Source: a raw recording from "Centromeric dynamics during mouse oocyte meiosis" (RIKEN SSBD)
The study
Confocal time-lapses of mouse oocytes in meiosis, on SUMO, PIAS ligases, Sgo2 and PP2A at centromeres, and on centromeric cohesion.

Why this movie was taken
It is one of a set of oocytes expressing tagged SUMO2 or SUMO3, in a conjugatable (gg) form or, for SUMO3, also a non-conjugatable (ga) form, presumably as a control. Here it is SUMO3gg, going by the folder name. Green is the tagged SUMO, which does not by itself separate free from conjugated protein. Magenta is not named and is probably H2B-mCherry (chromosomes). No drug or other treatment is stated. Single merged panel, a maximum projection of 10 planes 2.7 µm apart, so depth is lost. 0.085 µm per pixel, field 30 µm. 15 frames, about 9.41 min apart, 0 to 131.7 min; the meiotic stage at time 0 is not recorded. It is one of two recordings in the session, probably consecutive parts. Whole-field jumps are probably microscope re-centring. Smoothed, gamma 0.8, one fixed contrast per channel; a weak channel can show mostly background. Bleaching is uncorrected.

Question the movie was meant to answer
Where is tagged, conjugatable SUMO3 in the oocyte relative to the magenta signal, and does its distribution or level change over time?

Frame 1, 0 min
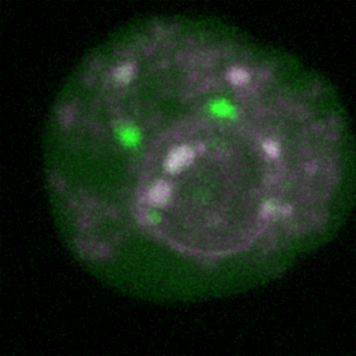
This is a fully formed mouse oocyte nucleus, the germinal vesicle, still in prophase I arrest or just released from it. Tagged SUMO3 fills a rounded compartment at least 25 µm across and is much weaker in the cytoplasm outside, so the nuclear envelope is probably still an intact barrier. Inside, chromatin (if the second marker is H2B) forms diffuse patches and a thin, partial rim around a nucleolus about 12 µm wide. That suggests a configuration at least partway to the surrounded-nucleolus state, which in other work accompanies transcriptional silencing and meiotic competence. The compact chromatin masses, several against the nucleolus, are probably chromocentres, where pericentromeric heterochromatin of several chromosomes clusters.

SUMO3 is about three times stronger over these masses than in the chromatin-poor nucleoplasm, in projection. Endogenous SUMO in mouse oocytes likewise fills the nucleoplasm and is deposited on pericentromeric heterochromatin (PMC9194678). Its strongest signal here, however, lies in two nucleoplasmic bodies 2 to 3 µm wide with little chromatin, plus a smaller one at the nucleolar edge. These are unlikely to be PML bodies, which mouse oocytes lack (PMC11354524); they may be speckle-like or other SUMO-rich bodies, or partly a product of overexpression.

SUMO ligases such as PIAS proteins attach SUMO to target lysines and proteases remove it, so these pools can turn over. The movie tests whether SUMO3 shifts between nucleoplasm, bodies and centromeric chromatin, especially if the envelope breaks down and chromosomes condense.

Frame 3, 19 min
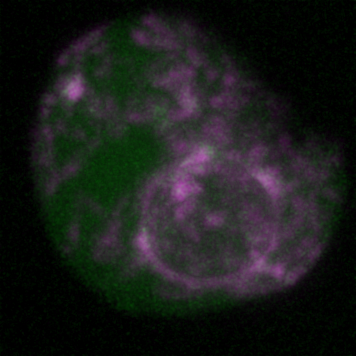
The oocyte is probably entering meiosis I: its nucleus deforms first, then its SUMO bodies disperse as chromatin begins to condense. By 9 min the envelope has a deep indentation beside the chromatin-rich region, possibly from cytoskeletal force; in other mouse oocytes, dynein stretches microtubule-organising centres within invaginations of the envelope before breakdown (PMC4501430). Both large SUMO3 bodies are still intact then, but by 19 min they and the smaller foci are gone, leaving at most faint haze.

Such joint loss within one interval suggests regulated disassembly, perhaps by SUMO proteases and rising CDK1 activity. Drift out of the imaged planes is less likely.

Chromatin sharpens into clumps and short strands at the nuclear periphery and around the persisting nucleolus, while the compact chromocentres loosen into irregular masses whose SUMO3 falls by roughly 40%. SUMO3 therefore leaves both the bodies and the pericentromeric chromatin, with no net shift onto centromeres. Diffuse SUMO3 drops only about 10-15% and remains confined to the nucleus, so the envelope still largely works as a barrier and leakage does not explain the larger losses.

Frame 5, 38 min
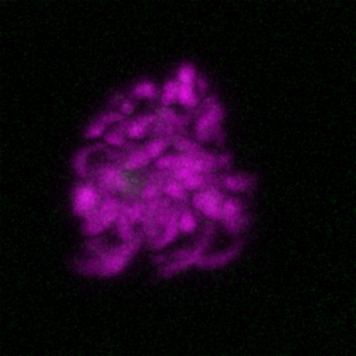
The oocyte has undergone germinal vesicle breakdown, and its chromosomes are now condensing and gathering together. Between 19 and 28 min the diffuse nuclear SUMO3 disappears and the nuclear outline and large round nucleolus are lost, so the envelope has most likely become permeable, probably through CDK1-driven disassembly of pores and lamina. Free SUMO3 would then dilute into a cytoplasm some thirty times larger; bleaching would not act so abruptly, although desumoylation could contribute.

Chromatin becomes a tangle of strands by 28 min, then thicker, brighter bodies by 38 min, probably condensing bivalents. Condensin-driven compaction would concentrate H2B. The whole group shrinks from about 19-20 to 18 µm long and 18 to 15 µm wide, perhaps drawn together by actin and early microtubules.

A fraction of SUMO3 is not diluted. Its strongest part is a patch about 3 µm wide among the chromosomes at 28 min, which weakens by 38 min. Several smaller patches on chromatin and a faint haze over the whole chromosome group also outlast the envelope, and fall together by about a third. The main patch is probably a nucleolar remnant: in a sibling oocyte with the same tagged form, the nucleolus itself keeps SUMO3 at breakdown and leaves a similar ball. The smaller patches may be SUMO3 retained on pericentromeric or other chromatin, but centromeres are not marked.

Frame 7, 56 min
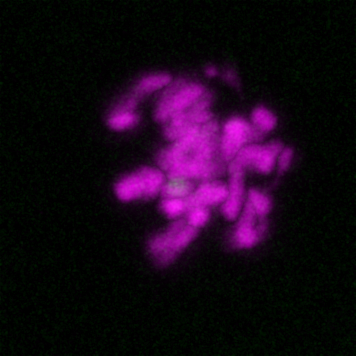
The oocyte's chromosomes are now individualising, probably as bivalents in early prometaphase I. At 47 min they are thicker strands in a still crowded tangle; by 56 min short, smooth rods about 4 µm long and bent or looped bodies stand apart around a merged central mass. The group still spans roughly 16 to 17 µm, so this interval is mostly compaction, with gaps opening between chromosomes, rather than further gathering. Condensins probably shorten and stiffen the chromatin while chiasmata and arm cohesin hold homologues together. In other mouse oocytes timely individualisation needs the early microtubule mass (PMC4501430), which is unlabelled here.

The strongest SUMO3 patch tightens into a clearer spot just under 2 µm wide and brightens again, so its weakening at 38 min was not a steady loss. A single spot does not match the many centromeres of some 20 bivalents; a nucleolar remnant seems likeliest. A much weaker, uneven SUMO3 haze also covers the chromosomes and recovers by about half from its 38 min level. It is probably chromatin-associated SUMO3 and does not resolve into one clear focus per bivalent. Recruitment, compaction or a better focal position could each explain the modest recovery.

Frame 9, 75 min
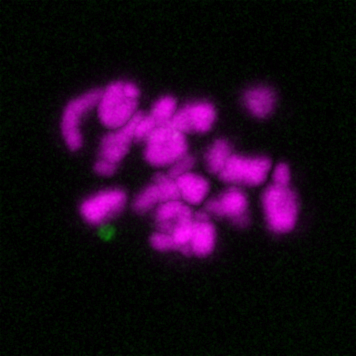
The oocyte's bivalents are now spreading apart in prometaphase I while they continue to compact. The merged central mass begins to separate by 66 min, and by 75 min it has resolved into stout rods, rounded bodies (some perhaps bivalents seen end-on) and one long curved chromosome. The group widens from about 16 to 20 µm along one axis but shortens slightly along the other, so the bivalents are being rearranged rather than simply swelling apart. Growing microtubules, chromokinesins and early kinetochore contacts probably push them outward; no aligned plate has formed.

The SUMO3 spot leaves the chromosome cluster: it lies at the edge of a rod by 66 min and by 75 min is a compact body about 1.5 µm wide with no detectable chromatin. This argues against a pericentromeric cluster and favours a nucleolar or other SUMO-rich remnant, probably carried along by the cytoskeleton or displaced by moving chromosomes.

The weak SUMO3 haze over the bivalents falls by more than half between 56 and 75 min while their H2B signal does not fall, so chromatin-associated SUMO3 is being lost, perhaps by desumoylation or release of its targets. A faint fleck over one central bivalent is too weak to call centromeric SUMO3.

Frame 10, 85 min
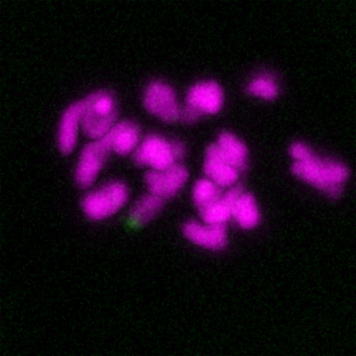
The oocyte's bivalents are still being pushed apart in prometaphase I, and unevenly. The group lengthens from about 20 to 24-25 µm while its width stays near 15 µm. Much of that gain comes from one outlying bivalent, which turns and moves roughly 4 µm farther out, while those on the opposite side hardly shift. The crowded centre splits into a loose chain and a separate cluster, with a chromatin-free gap between them. This selective movement fits microtubules and chromokinesins acting on chromosome arms; in other mouse oocytes bivalents begin to gather into a prometaphase belt only about 2 h after envelope breakdown (PMC4501430). No plate is visible here.

The SUMO3 body moves about 2 µm away from its former neighbour, which stays nearly in place, so it was not firmly attached to that bivalent. It now lies at the tip of another rod and has lost roughly 30% of its signal without becoming wider. Mouse centromeres lie near chromosome ends, but projection could create this contact, and no other bivalent shows a matching focus, so chance contact or capture of a remnant seems likelier than centromeric recruitment. The SUMO3 haze over the bivalents has weakened again.

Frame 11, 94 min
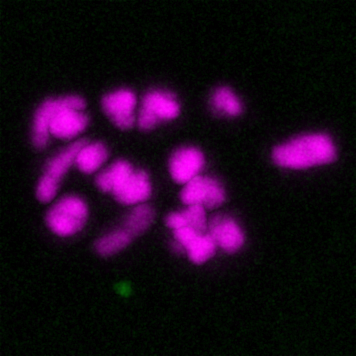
The oocyte's bivalents remain in prometaphase I, but their overall spreading has slowed. The group is about 25-26 µm long and still about 15 µm wide, and most neighbours keep their relative positions. Movement is now more local: the outlying bivalent swings round and shifts about 3 µm relative to the main group, while the separate cluster opens into rounded bodies above a still overlapping knot. Probably microtubules and chromokinesins are reorienting individual bivalents, with kinetochore attachments still changing, as in other mouse oocytes at this stage. No plate has formed.

The SUMO3 body has left the bivalent tip, moving about 5 µm relative to the chromosomes, and lies outside the group with a gap of about 3 µm. This supports chance or transient contact over stable centromeric recruitment. It is compact and about as bright as at 85 min, still below its level at 66-75 min, so the earlier decline was not a momentary loss of focus. Microtubule forces or cytoplasmic flow may carry this remnant outward. SUMO3 over the bivalents is now barely above the surrounding cytoplasm, and none shows a discrete focus.

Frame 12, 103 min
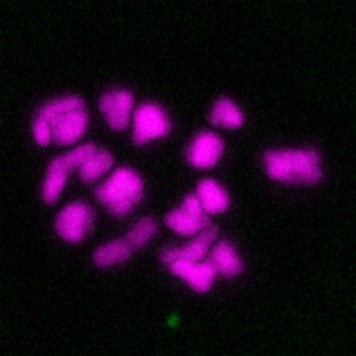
The oocyte's bivalents are still in prometaphase I, and the overlapping knot is now being pulled or pushed apart while the rest of the group stays nearly in place. Its lower members move 2 to 2.5 µm outward, and one rounded bivalent above them moves about 2 µm the opposite way. The group therefore widens from about 15 to 17.5 µm, and the knot resolves into separate bent and rod-shaped bodies. The outlying bivalent instead returns about 1.5 µm toward the others, shortening the group slightly. These opposed movements suggest local microtubule forces and changing kinetochore attachments rather than bulk flow. No plate is visible; in other mouse oocytes, bivalents at this stage occupy a belt around the young spindle. One dim rod now has a waist, perhaps two homologues joined by a chiasma.

The SUMO3 body travels about 5 µm along the edge of the group and remains free of chromatin, while nearby bivalents move much less. It thus behaves as an independent remnant, and no centromeric SUMO3 foci appear.

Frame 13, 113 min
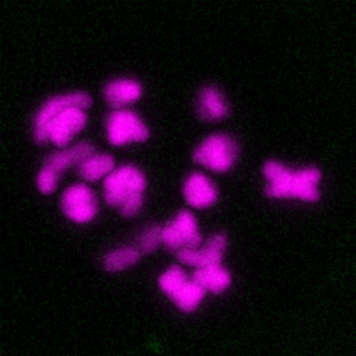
The oocyte's bivalents keep rearranging in prometaphase I, each shifting about 1 to 2 µm with no plate forming. The group widens again, from about 17.5 to 20 µm, as the lowest bivalents move outward while one at the opposite edge moves the other way; its length stays near 25 µm. Near that edge, two side-by-side bivalents become stacked. Such uneven motion fits individual microtubule pushes and unstable kinetochore contacts rather than bulk flow.

The outlying bivalent changes from a blunt rod to a four-lobed body with a waist. This is probably two homologues held by a chiasma and arm cohesin, with their arms or chromatids now resolving, though rotation into a clearer view may contribute. Its length is unchanged, so it shows no clear stretching across a spindle.

The SUMO3 body drifts a further 2.5 µm or so outward. It becomes fainter and more diffuse, with less than half of its total signal at 103 min. Blurring fits a move out of focus, but the body has been losing signal since about 66 min, so gradual loss of its SUMO3 probably contributes. No centromeric SUMO3 foci appear.

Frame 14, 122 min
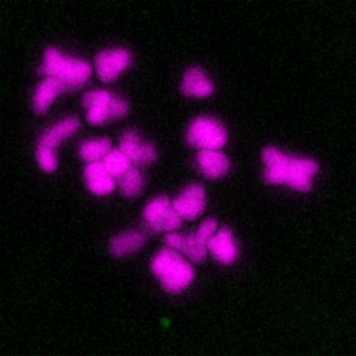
The oocyte's bivalents are still in prometaphase I and rearranging locally, while the spreading of the whole group has almost stopped. The group stays about 24 µm long and 20-21 µm wide. Most bivalents and the SUMO3 body move roughly 2 µm the same way, which looks like spindle drift or re-centring. Against this common shift, the overlapping pair at one edge is rearranged, a rounded bivalent moves about 2 µm inward against its lobed neighbour, and two others come into contact. Such exchanges suggest unstable kinetochore attachments and microtubule pushes; no plate has formed.

More chromosomes now show distinct lobes, perhaps homologues and chromatids resolving, although the new lobed cluster may be several bivalents overlapping in projection. The outlying four-lobed bivalent keeps its form and 4-5 µm length, supporting an intact bivalent with no clear sign of stretching.

The SUMO3 body is a compact focus under 1 µm wide again, so its blur at 113 min was probably defocus. Its total signal has not recovered, however, and is about a quarter of that at 66 min; the remnant seems to be shrinking or shedding SUMO3. It lies 2-3 µm from the nearest chromosome. SUMO3 over the bivalents can no longer be distinguished from the surrounding cytoplasm, and no centromeric foci appear.

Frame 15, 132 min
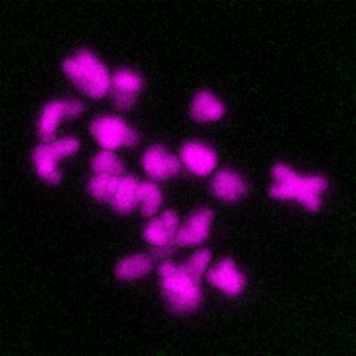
The oocyte ends the recording still in prometaphase I, with bivalents trading neighbours and no plate. Most shift about 2 µm together, probably by spindle drift or re-centring. Against this motion, the rounded pair separates by about 1 µm, and one member leaves the lobed cluster, confirming that several bivalents overlapped there. Bivalents now surround a chromatin-free centre, perhaps the young spindle; without labelled microtubules or depth, this is a guess. Envelope breakdown was just under 2 h ago, and in other mouse oocytes bivalents begin to congress into a prometaphase belt at about 2 h (PMC4501430), so the lack of a plate is expected. At one edge, a curved bivalent leaves its overlapping partner and meets another end to end. The outlying bivalent shows sharper lobes but stays near 5 µm long, consistent with intact cohesion and no added stretching.

The SUMO3 body is no longer seen whole. A faint trace at the field edge, close to where the common shift and its outward drift would carry it, suggests that it is leaving the field, so its disassembly cannot be inferred. SUMO3 over the bivalents is indistinguishable from the cytoplasm and shows no centromeric foci; conjugates below detection remain possible.

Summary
This mouse oocyte leaves prophase I and reaches prometaphase I. At 0 min its nucleus concentrates tagged SUMO3 in the nucleoplasm, in bright bodies and over compact chromatin masses, probably chromocentres. The nucleus is deeply indented by 9 min. By 19 min the SUMO3 bodies disappear and the chromocentres lose roughly 40% of their SUMO3, as chromatin begins to condense. Between 19 and 28 min the envelope breaks down and the diffuse nuclear SUMO3 is lost, probably by dilution into the cytoplasm, perhaps with desumoylation.

The chromosomes then gather and compact, presumably through condensins, and stand apart as probable bivalents by 56 min. From 66 to 113 min the group spreads from about 16-17 µm to 25 by 20 µm, probably driven by microtubules and chromokinesins, which are unlabelled here. Spreading then slows while bivalents keep trading neighbours. Lobed forms fit homologues still joined by chiasmata and arm cohesin. A weak SUMO3 haze on the chromosomes fades after 56 min and is undetectable by 122 min. One brighter SUMO3 body leaves the chromosomes and dwindles. No plate or separation appears by 132 min.

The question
The movie answers partly. SUMO3 distribution and local level clearly change: at 0 min it is nuclear, strongest in bodies with little chromatin and weaker over the compact masses. The bodies are gone by 19 min and the nuclear pool by 28 min. Afterwards two pools remain. One is weak, uneven signal on the chromosomes, strongest at 28-56 min and then lost although H2B does not fall, so bleed-through from H2B cannot explain it. The other is a body among the chromosomes at 56 min, at a rod tip at 85 min, off chromatin from 94 min and reduced to a trace at the field edge at 132 min.

No frame shows one clear SUMO3 focus per bivalent, and projection can create overlap. In one oocyte with non-conjugatable SUMO3, signal also lingers at the nucleolar site and faintly on chromosomes, but the chromosome signal is smoother and no compact body persists. Three conjugatable-form oocytes, this one included, show both the patchier signal and a lasting body, so conjugation probably contributes. Contrast differs between movies, and without a centromere marker centromeric location cannot be settled.

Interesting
1. The SUMO3 bodies disappear, and chromocentres lose SUMO3, before the nucleus loses its diffuse SUMO3. This suggests active disassembly, perhaps through CDK1 or SUMO proteases, rather than dilution. The order is fairly sure here, the cause is not. In one sibling oocyte similar bodies also fade in the last frame before breakdown, while in another a bright focus over the nucleolus lasts until that frame. The bodies are unlikely to be PML bodies, which mouse oocytes lack (PMC11354524). Faster imaging with a speckle marker such as SC35, with CDK1 or SENP inhibition, would test it.

2. A SUMO3 body survives envelope breakdown, moves 4-5 µm relative to the chromosomes in single intervals and loses about three quarters of its signal between 66 and 122 min. It is probably a nucleolar remnant: in a sibling oocyte, the nucleolus keeps SUMO3 at breakdown and leaves a similar shrinking body. Its independence from chromosomes is fairly sure; its identity, and its continuity between frames, are less so. Bleaching or focus could add to the decline. Fibrillarin and tubulin labelling, nocodazole and more SUMO3ga oocytes could decide.

3. One bivalent stays apart from 85 min and becomes four-lobed, yet remains 4-5 µm long. It may lack tension-bearing attachment to both poles, but the recording ends just before the time, about 2 h after envelope breakdown, when bivalents begin to congress in other mouse oocytes (PMC4501430), so this may be normal. Confidence is low, because depth is lost and attachment is not seen. Kinetochore and cold-stable microtubule staining, with longer 3D tracking, would show its attachment and whether it aligns.

